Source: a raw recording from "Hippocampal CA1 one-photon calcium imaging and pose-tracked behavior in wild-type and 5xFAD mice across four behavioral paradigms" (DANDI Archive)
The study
The authors imaged dorsal hippocampal CA1 through a GRIN lens with a head-mounted miniscope in freely moving mice, in three open-field paradigms and a contextual fear task. The collection is for asking how CA1 cells represent place, movement, objects and context across days, genotypes and treatments.

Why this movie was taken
It is one recording of many, not chosen for its content. Wild-type female H06, 7 months, no drug listed, is on day 1 of 4 in a 44 x 44 cm arena with four fixed objects. GCaMP6s (AAV, CAG promoter) brightens as calcium rises in active neurons. Left: fluorescence, fixed contrast. Right: local dF/F above each pixel's 30th percentile, diffuse background removed, black 0 to white +10.9%; field-wide changes show only on the left. The 59.43 s clip starts 33 s into the session; 178 frames, about 0.34 s apart, each averaging 10, so fast events are blurred. Pixels 2.22 µm. The video is the authors' motion-corrected version, with lossy compression (blocky texture) and no bleaching correction. Scored behaviour: speed 0-1 cm/s until about 22 s, 2-5 cm/s at about 24-42 s, then 0-1 cm/s; at object 3 23.7-25.0 s; auto-scored rearing 33.3-36.7 s; centre zone throughout.

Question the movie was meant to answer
Which CA1 cells show calcium changes, when and where, and do these relate to movement, rearing or the object visit?

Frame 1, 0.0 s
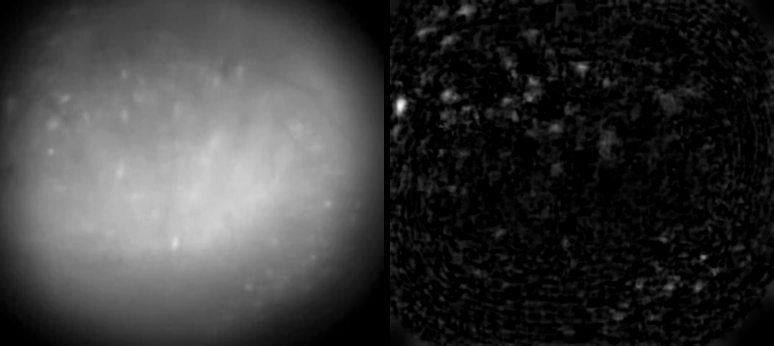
Dorsal CA1 is a thin sheet of pyramidal cells that receives input from CA3 and entorhinal cortex, with local interneurons controlling when those cells fire. In other work, many CA1 pyramidal cells fire at particular places as an animal moves, whereas during stillness small groups fire briefly with sharp-wave ripples. Spikes, especially bursts, let calcium into the soma, and GCaMP6s reports it with a slow decay lasting up to seconds, so each flash here outlasts the firing behind it. CAG is not specific to pyramidal cells, so some signals could come from interneurons or other cells. The experiment asks which cells become active as this mouse goes from stillness to walking, an object visit and rearing.

The mouse is now almost still, and activity is sparse. One cell at the edge of the field has strongly raised calcium, while a loose group of cells further in shows weaker rises, perhaps the tails of earlier firing or out-of-focus somata. Several cells that stand out in raw fluorescence barely register in dF/F, so their brightness probably reflects high indicator expression or steady calcium rather than a current transient. The broad haze is mostly out-of-focus tissue and neuropil fluorescence.

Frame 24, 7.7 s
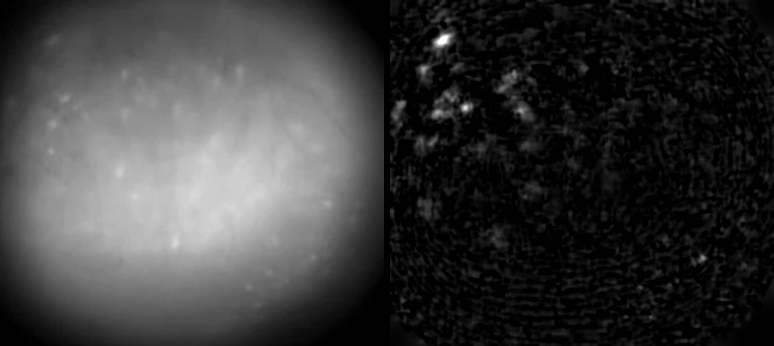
While the mouse stays almost still, calcium activity passes between small sets of CA1 cells instead of rising across the whole population. The edge cell loses about two thirds of its signal by 4.4 s and then rises again at 5.0 s, so it fired anew instead of simply staying bright. One cell further in flashes at about 1.3 s, fades, then rises again by 6.4 s, which also points to renewed firing. Two close neighbours are recruited in turn: one rises at 1.7 s, the other at about 2.4 s, and the second fades more slowly. Of two small cells that brighten on the opposite side, one fades by about 4 s while the other stays partly raised beyond 6 s. By 7.7 s a previously quiet cell has become the strongest in the field, its calcium rising within about 0.7 s.

Such turnover fits intermittent recruitment during stillness, perhaps by sharp-wave ripples, but without electrical recording and with this temporal averaging, ripples cannot be identified. The softer patches are probably out-of-focus cells or neuropil.

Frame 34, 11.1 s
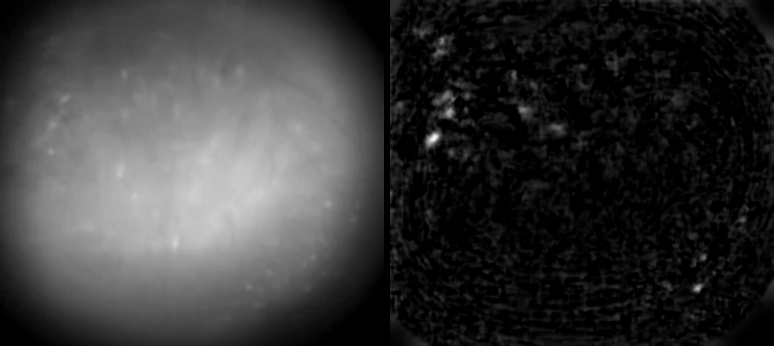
The still mouse's CA1 keeps handing activity from one small set of cells to another, with no population-wide rise. The cell that led at 7.7 s stays bright for about another second, then fades over roughly 2 s to a faint remnant. That decline fits GCaMP6s slowly releasing calcium after firing has stopped or dropped. As it dims, a second weak spot shows beside it, probably a neighbouring cell or a process. Near the edge, the cell that rose at 1.7 s, and had since returned to baseline, goes back up between 10.4 and 11.1 s to become the strongest in the field. The rise is steep enough to suggest a burst, and it shows the same cell being recruited twice without walking.

Other cells change more gently: one near the middle of the active group brightens from 8.4 s, peaks near 9.4 s and fades, while its neighbour stays moderately raised. On the opposite side, one small cell weakens as another strengthens from 9.4 s. Because the mouse hardly moves, new places are unlikely to explain this turnover. Internally generated activity is more plausible. Small head or whisker movements cannot be excluded: in head-fixed mice, about half of CA1 place cells fire more in their field during active than quiet immobility (PMC13400744).

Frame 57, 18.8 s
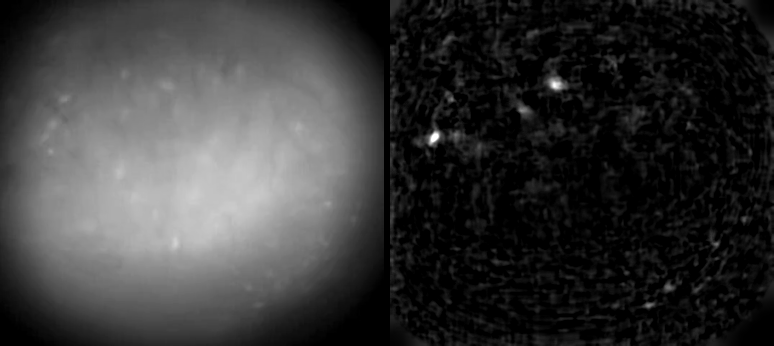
While the mouse remains nearly still, CA1 both recruits a new cell and reactivates one that had just been active. The edge cell that led at 11.1 s fades to a faint remnant by 13.8 s and is near baseline by 16.1 s, then becomes bright again at the same spot by 18.5 s. Its calcium had largely cleared in between, so this is a new bout of firing, the third in this cell after those at 1.7 and 11.1 s. Rises 7-9 s apart in a still animal suggest that the cell is repeatedly favoured by the resting network.

A quiet cell further in rises sharply between 13.8 and 14.8 s and becomes visible in raw fluorescence too. By 18.8 s it has lost only about a third of its raw signal, whereas the edge cell lost half within 3 s. This slow, smooth decline could mean continuing sparse spikes or slower calcium clearance in that cell.

Its neighbour stays moderately raised throughout, while different small cells on the opposite side brighten by 16.1 s, then weaken. A broad, soft rise near the edge from 12.4 s probably comes from out-of-focus cells or neuropil. Such reuse without walking still favours internally generated activity.

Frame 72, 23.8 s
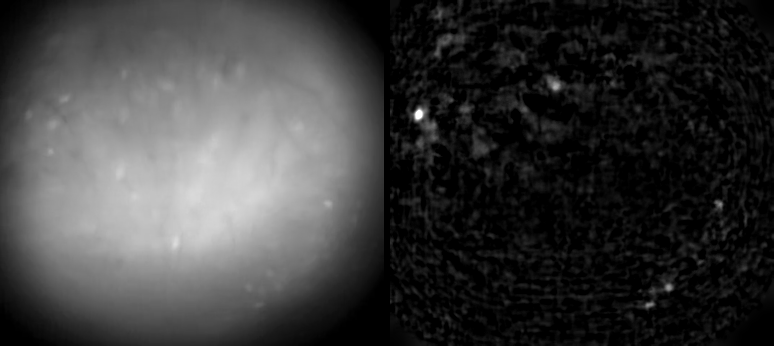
CA1's active set changes as the mouse passes from stillness to walking. The reactivated edge cell loses most of its calcium over about 4 s, while a close neighbour goes from near baseline at 22.2 s to the strongest in the field at 22.8 s, bright enough to show in raw fluorescence, and stays high at 23.8 s. Its rise comes about a second before the scored object visit and close to movement onset, so contact with object 3 did not start it. Approach, a place response or starting to move are all possible, but one event cannot separate them.

Earlier, still during rest, two adjacent cells brighten together at 20.5 s and fade over roughly 2 s, a brief co-activation. The cell further in declines slowly but remains raised. On the opposite side, one small cell rises again by 22.8 s and another strengthens by 23.8 s.

Raw background fluorescence also brightens by 23.8 s, perhaps from broader neuropil activity with movement, although blood-volume or focus changes could do the same.

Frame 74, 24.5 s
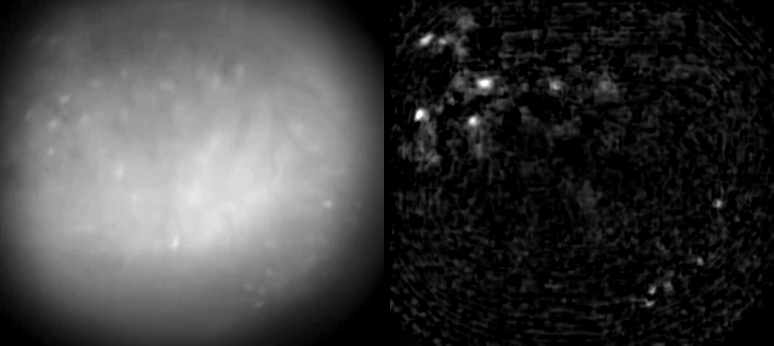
CA1 now recruits several cells almost at once, the most synchronous event so far, while the mouse walks and is scored at object 3. Between 24.2 and 24.5 s, two cells inward from the edge cell go from faint haze to compact bright somata. A cell near the field margin also sharpens and brightens, with a weaker spot beside it, and one small cell on the opposite side has risen since 23.8 s. Such a rise in separate cells within less than a second suggests bursts driven by shared input. The edge cell stays high but begins to weaken, so the new cells join it rather than replace it.

The steep rises come more than half a second after the scored visit began, so they could reflect the object, its location or continued walking; a single visit cannot separate these. Raw fluorescence across the whole field has climbed about 11% above its resting level in just over a second, starting before the visit. This is much broader than the cell signals and consistent with wider neuropil activity at movement onset, though focus or blood volume could contribute. The cell further in changes little, so bright somatic recruitment remains selective.

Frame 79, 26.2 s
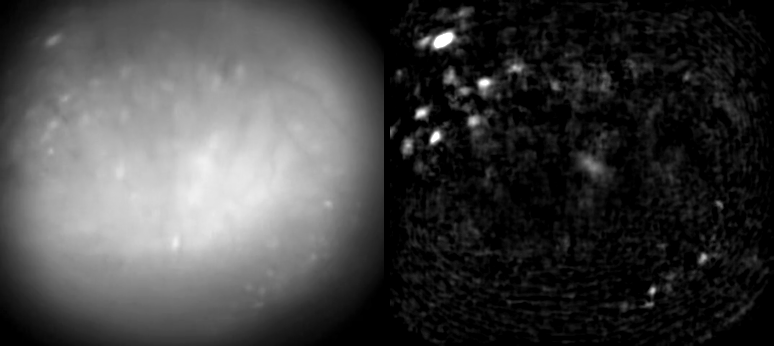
CA1's active set keeps turning over as the mouse walks on from object 3, now mixing newly recruited cells with cells already used at rest. The weak spot beside the margin cell proves to be a separate neighbour: it matches that cell by 25.2 s, then becomes the strongest in the field and stands out in raw fluorescence, while the margin cell fades. It lies exactly where the cell that led at 7.7 s was, so this is most likely the same cell firing again, about twice as strongly as at rest.

Of the two inward cells, one dims clearly and the other only slightly. Near the edge, the cell already active at 1.7, 11.1 and 18.5 s rises again between 25.2 and 25.9 s, its fourth bout, and an opposite-side cell strengthens from 25.5 s.

These later rises largely follow the scored end of the visit at 25.0 s, so ongoing contact is an unlikely driver. A staggered handover could reflect place-related firing along the path, but one pass cannot show this, and firing of the same cells during stillness shows that their activity is not confined to walking. A broad, soft central rise probably comes from out-of-focus cells or neuropil.

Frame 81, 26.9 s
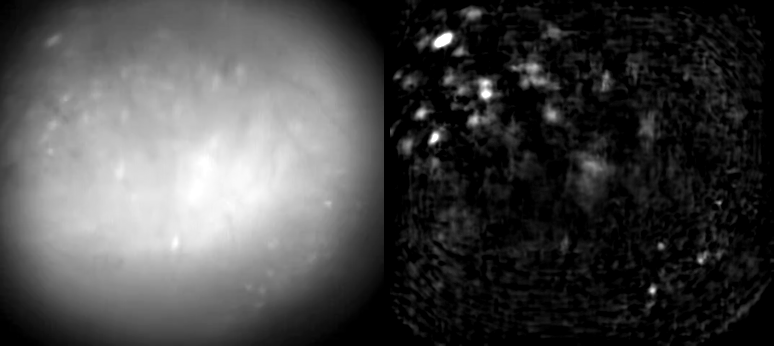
CA1 keeps adding cells as the mouse walks away from object 3, while the whole field brightens steeply. Directly beside the brighter inward cell, an adjacent spot emerges at 26.5 s and overtakes it by 26.9 s. Both remain visible in place as the first dims, so this is probably a second soma becoming active rather than one cell shifting. Another cell deeper in the field rises from near baseline within about a third of a second, while a small opposite-side cell appears as its neighbour weakens. The strongest cell is clipped in dF/F, but its raw excess over its surroundings is already falling from a peak at 26.2 s.

Raw fluorescence across the field climbs from about 16% to 24% above its resting level in this interval, and soft patches strengthen among the inward cells and in the centre. Vessel shadows keep their contrast while steadily bright somata stand out less. Light added by out-of-focus tissue or neuropil below the vessels would do this, whereas blurring or a blood-volume change alone would not easily do both. Broad neuropil activity with walking is therefore likely, but unproven. Adjacent cells switching on in sequence does not show that they are connected or share a place field.

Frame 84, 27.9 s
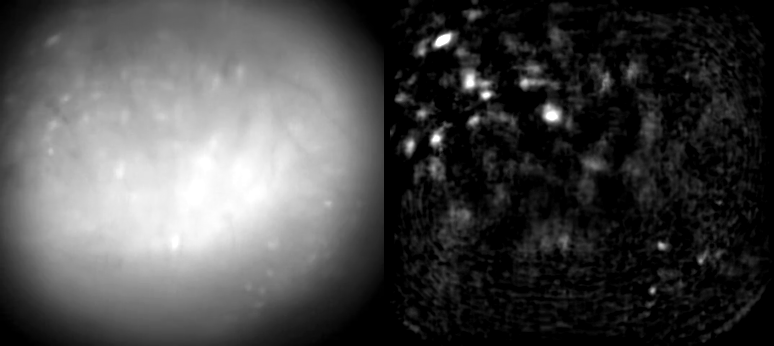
CA1 keeps passing activity to new cells as the mouse walks on, and the balance shifts further inward. The deeper cell that switched on at 26.9 s keeps gaining calcium over the next second and becomes one of the strongest in the field. GCaMP6s rises in a fraction of a second after one brief burst, so this longer climb suggests repeated spikes or bursts.

Beside the adjacent pair, another cell is barely detectable at 27.2 s, appears as a soft glow at 27.5 s and is bright by 27.9 s. Meanwhile the pair's earlier member nearly fades out and the later one dims, matching their order of onset. The margin cell's neighbour is still clipped in dF/F but dims in raw fluorescence, so its calcium is probably falling.

On the opposite side, one small cell fades while another strengthens. The soft central patch also weakens as raw background brightens, so local recruitment does not simply follow the field-wide rise. The staggered sequence could reflect changing position, but continued walking alone could also explain it.

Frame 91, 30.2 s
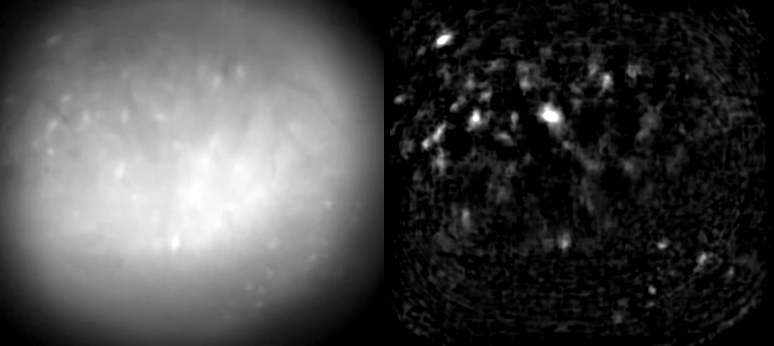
CA1's active set of cells now contracts as the mouse keeps walking, although the field-wide brightening holds. The three neighbouring inward cells recruited by 27.9 s fade over about 2 s, consistent with GCaMP6s decay after firing stops or drops. The deeper cell stays clipped throughout, over 3 s after its onset, so it has probably kept firing. The margin cell's neighbour also remains high, though its bright area shrinks as its calcium falls.

Recruitment continues on a smaller scale: a new spot appears beside the bright cell near the edge by 28.5 s, probably a neighbouring soma, and a weak inward signal strengthens by 29.9 s. That signal lies within about 8 µm of one of the two inward cells that rose near object 3, so it is either that cell firing again or one overlapping it. A faint streak leading from the deeper cell toward the centre by 30.2 s could be a filling process, but neuropil or a vessel border could look the same.

Raw fluorescence slips only from about 27% to 25% above its resting level. It thus stays raised while local recruitment slows, so the diffuse signal is not simply the sum of the bright cells seen here; unseen cells, axons and dendrites could sustain it.

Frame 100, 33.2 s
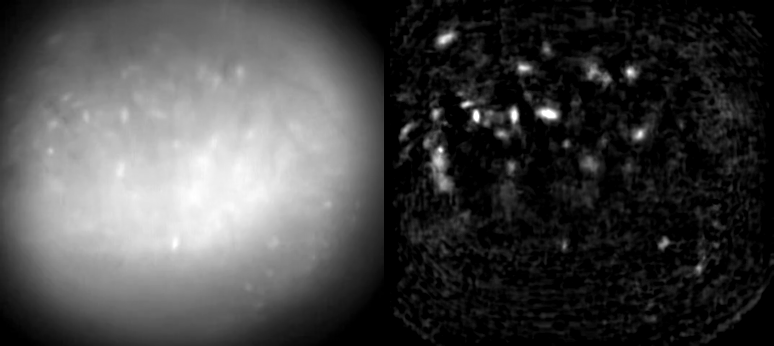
CA1 recruits again after the contraction, but with more staggered timing than in the burst near object 3. The inward cell that was strengthening at 29.9 s becomes one of the brightest by 30.9 s, and another cell toward the margin brightens at about the same time. The margin cell's neighbour fades until 32.6 s, then turns upward by 33.2 s, so it has probably begun firing again.

Several small somata brighten more slowly and nearly in parallel up to about 33 s, including one between the inward and deeper cells and two farther across the field. Most were already visible in raw fluorescence at rest. Their shared gradual course is unlike the abrupt rises elsewhere, so it may reflect a common slow increase in firing or a small axial shift that brings them into focus, more than separate bursts. The active region moves less than about 1 µm sideways, so lateral tissue movement is unlikely to explain it.

The deeper cell's calcium falls until about 32 s and then holds level, suggesting partial decay followed by continued firing. The streak beside it has gone by 31.6 s, so it was not a lasting filled process. All of these rises begin before scored rearing at 33.3 s, so an upright posture did not start them; changing position, continued walking or preparation to rear could contribute.

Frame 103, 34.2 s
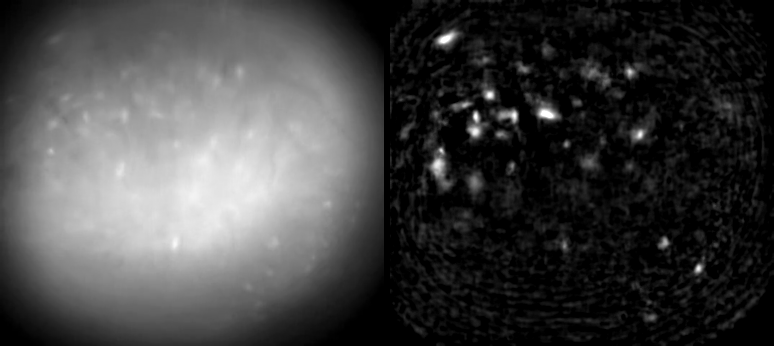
CA1 swaps some of its active cells as rearing begins, while the field-wide signal starts a steep fall. Directly beside one of the bright inward cells, a second soma emerges as a faint glow at 33.6 s and is bright by 33.9 s, while the first dims but stays in place, so these are probably two cells. Another nearby cell goes from near baseline at 33.9 s to a compact bright spot at 34.2 s, a rise steep enough to suggest a burst. The margin cell's neighbour, already climbing just before rearing, nearly triples its raw excess over its 32.6 s low by 34.2 s, and one small opposite-side cell strengthens over the same second.

Meanwhile some cells farther out weaken, but the deeper cell remains high. Raw fluorescence drops from about 22% to 16% above its resting level within a second, so a field-wide brightening does not explain the new signals. Diffuse activity and somatic activity are moving in opposite directions here. The new onsets follow or straddle the start of rearing, making a link to posture or head movement possible, but similar turnover occurred before it. Slight axial movement during rearing could also alter the softer patches.

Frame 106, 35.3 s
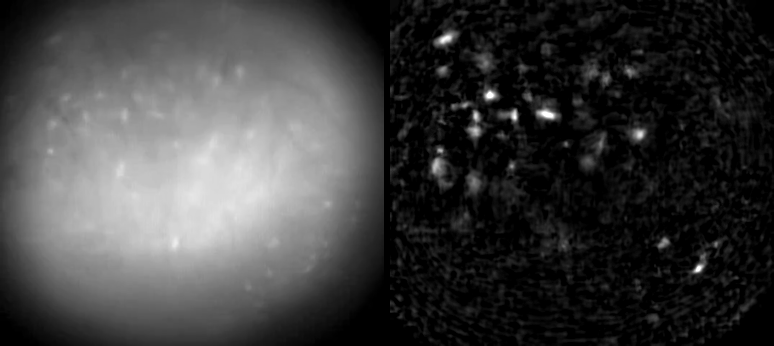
CA1 mostly holds its set of active cells as scored rearing continues, while the field-wide fluorescence raised during walking collapses. Raw fluorescence drops from about 16% to 10% above its resting level over this second, and has lost more than half of its rise since just before the rear. Reduced neuropil drive as walking gives way to rearing is plausible, but a change of focus or blood volume with posture could contribute.

Against this fall, the compact inward cell that switched on at 34.2 s gains more calcium by 34.6 s and stays high to 35.3 s, so its firing probably continued past the first burst. The deeper cell also holds level, and the margin cell's neighbour stays high after its late rise. The soma pair beside the compact cell dims over the second, fitting GCaMP6s decay as firing drops.

A weak spot appears near the margin cell's neighbour by 34.9 s and persists, probably another cell. On the opposite side, the strengthening cell grows brighter while a smaller signal emerges beside it, perhaps a neighbour or a process. A thin streak beside the soft central patch and a more ring-like edge patch could reflect processes, neuropil or slight defocus. Sustained activity in cells recruited before and during rearing argues against one shared rearing response.

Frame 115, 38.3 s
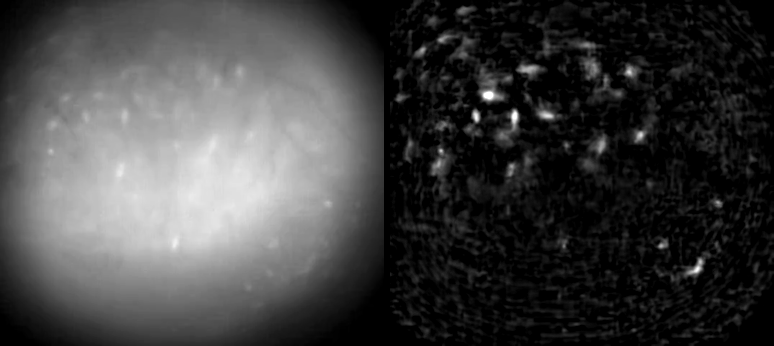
CA1 keeps part of its active set as scored rearing ends at 36.7 s, while other cells gain or lose calcium without a common response. The compact inward cell stays clipped throughout, so its firing probably outlasted the rear. The deeper cell, active since 26.9 s, now fades gradually, fitting a drop in firing followed by slow GCaMP6s decay, and the bright cell near the field margin also fades to a faint remnant.

Two small cells flank the compact cell as narrow ovals. The one nearer the edge gains signal between 36.6 and 37.3 s and then weakens, which fits a brief new bout around the posture change. The other looks brighter in dF/F but hardly changes relative to its own surroundings, so it probably did not fire anew. Raw fluorescence also recovers, from about 8% above rest at 36.3 s to 13% by 38.3 s, which suggests that diffuse activity returns as the rear ends.

The streak-like spot that appears beyond the compact cell at 38.3 s lies within about 15 µm of the cell that brightened toward the margin at 30.6 s. It is therefore more likely that cell, or a close neighbour, becoming active than a movement effect, although its stretched shape and those of signals near the margin remain hard to interpret.

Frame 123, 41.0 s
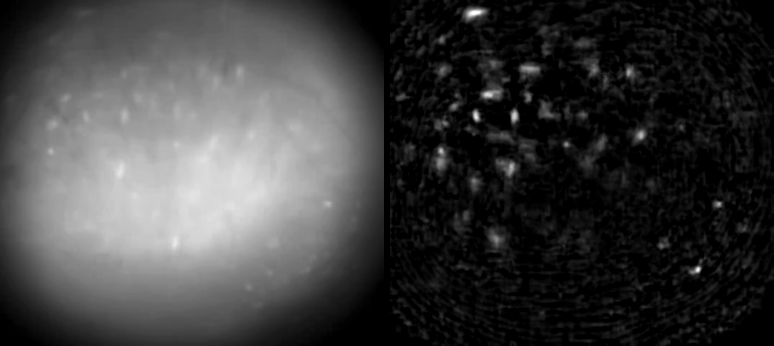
CA1 recruits a few more cells as the mouse keeps walking, while a cell carried over from rearing finally winds down. At the field margin, a cell with only a faint signal at 38.6 s is clipped by 39.3 s and stays bright to 41.0 s, shrinking slightly. It probably fired a strong burst, perhaps with further spikes; its stretched outline may come from optics at the lens edge. A soft patch deeper in rises over the same interval, then fades by 41.0 s, as expected of an out-of-focus cell's transient. With onsets over 2 s after rearing ended, walking or a new position is a likelier context than posture change.

The compact cell stays clipped until about 40.0 s, then dims, suggesting its firing dropped after roughly 6 s of activity. Its two oval flankers persist, so they were not just a momentary focus shift at the end of rearing, whereas the streak-like spot spreads and fades. Raw background dims too, without all cells following.

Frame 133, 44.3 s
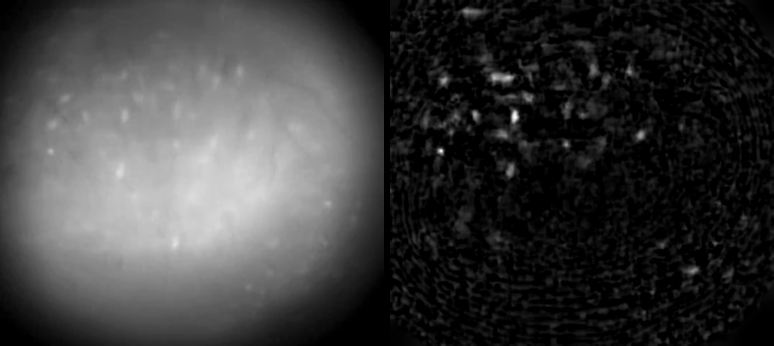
CA1's active set thins out as the mouse slows to near-stillness at about 42 s, with recruitment confined to a small local group around the stop. Right beside the fading compact cell, a neighbour appears as a soft glow at 42.0 s and becomes the brightest inward signal by 42.6 s, while the compact cell is nearly gone by 43.3 s. Both are visible at 42.0 s, so these are probably two cells. The newcomer then dims as a second spot about 30 µm away strengthens to a peak near 44.0 s. The bar-like signal they form has two separate maxima, so it is more likely two cells active in succession than one soma distorted by movement.

The margin cell and the brightest opposite-side cell lose calcium gradually over about 3 s, and several soft patches also fade, as expected if firing falls and GCaMP6s signals decay. Reduced drive on stopping is plausible, but some losses began during walking. One oval flanker weakens while the other stays high, and a small edge spot persists as the haze beside it clears, so stopping does not silence all cells. Raw background dims too, perhaps from less neuropil activity, though focus or blood volume could contribute.

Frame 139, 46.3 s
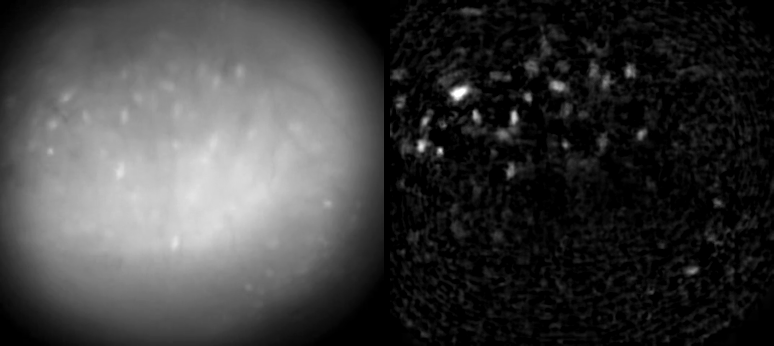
CA1 resumes recruiting cells one after another more than 2 s after the mouse has slowed to near-stillness, so the thinning at the stop did not last. A cell near the field edge goes from faint to bright between 44.3 and 44.7 s, then loses much of its signal over about a second, fitting a brief burst. As it fades, a neighbour beside the persistent small edge spot appears at 45.0 s and stays bright. Farther inward, one cell climbs from 44.7 to 46.0 s, probably through repeated spikes. It sits where the slowly fading cell of 14.8 s was, so it is most likely that cell recruited again at rest after having fallen silent during the walk. Another inward cell is near baseline at 45.7 s, bright at 46.0 s and clipped by 46.3 s, suggesting a strong burst.

The bar-shaped pair keeps fading while both oval flankers stay raised. Raw background rises only a few percent, so these sharp local rises are not a field-wide effect. Such staggered turnover resembles the early rest period, down to the reuse of at least one cell, and favours internally generated activity over changing position, though small head movements remain possible and ripples cannot be identified.

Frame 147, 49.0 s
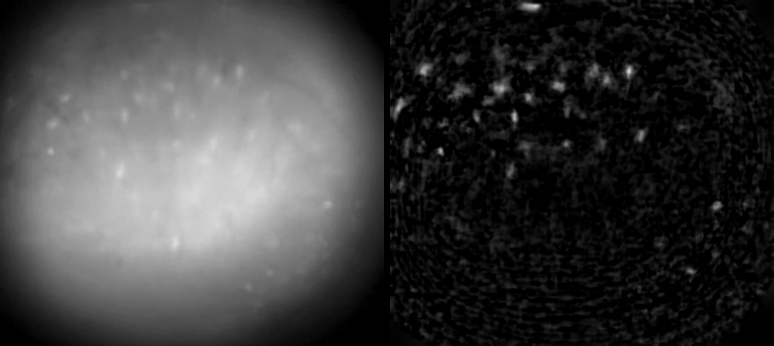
CA1 keeps turning over its active set while the mouse stays almost still, and again draws on cells that fired in the first rest period. The inward cell that was clipped at 46.3 s holds its peak briefly, then loses most of its calcium between 46.7 and 49.0 s. That course fits one strong burst followed by GCaMP6s decay, without the prolonged firing seen in the compact cell during rearing. The neighbour of the small edge spot also fades by about 47.7 s, whereas the spot itself persists.

Meanwhile, a cell at the near margin is raised from 46.7 to 49.0 s. It is in the position of the edge cell that was bright at the start, which had also flashed at about 19.5 s. Another cell further in is a faint haze at 48.0 s and compact by 48.7 s, at the same spot as a cell that fired at about 6.4 s. Neither showed a clear rise during the walk, so both seem to be used mainly in stillness within this short clip. A third cell brightens beside the fading inward cell at 49.0 s, and on the opposite side one small cell strengthens as another weakens.

Both oval flankers dim. Raw background peaks near 47 s and then falls by a few percent, perhaps from less diffuse activity. A stretched spot at the far margin appears only at 49.0 s, too late to separate recruitment from edge motion.

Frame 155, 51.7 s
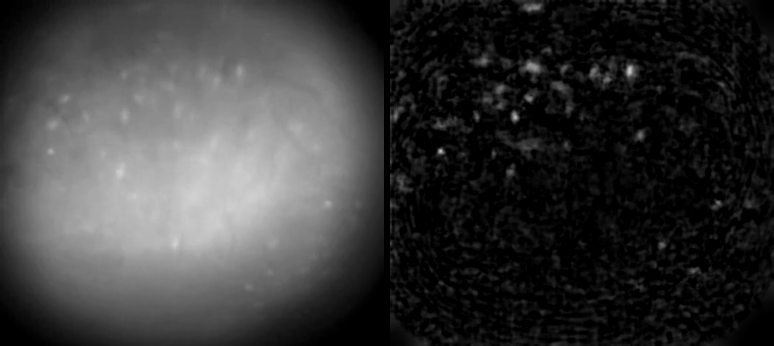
CA1's active set thins again while the mouse stays almost still, with more cells losing calcium than gaining it. The near-margin cell that climbed until 48.7 s, the haze-turned-compact cell and the one beside the fading inward cell all dim together between 49.4 and 50.0 s. GCaMP6s decay after their firing dropped fits, but such a shared, quick loss could include a small focus shift. Compact neighbours, including the small edge spot, stay bright, so any such shift did not dim every cell.

Recruitment is weak: one soft inward cell appears at 50.0 s, dips near 50.7 s, then climbs to its brightest at 51.7 s, probably from renewed firing, while a fainter neighbour joins by 51.4 s. The opposite-side cells fade, with only a small spot gaining from about 50.4 s.

Raw background also dims, perhaps from less neuropil activity. The stretched far-margin spot lasts about 2 s before weakening, so it was more than a momentary jolt, though an optical edge effect remains possible.

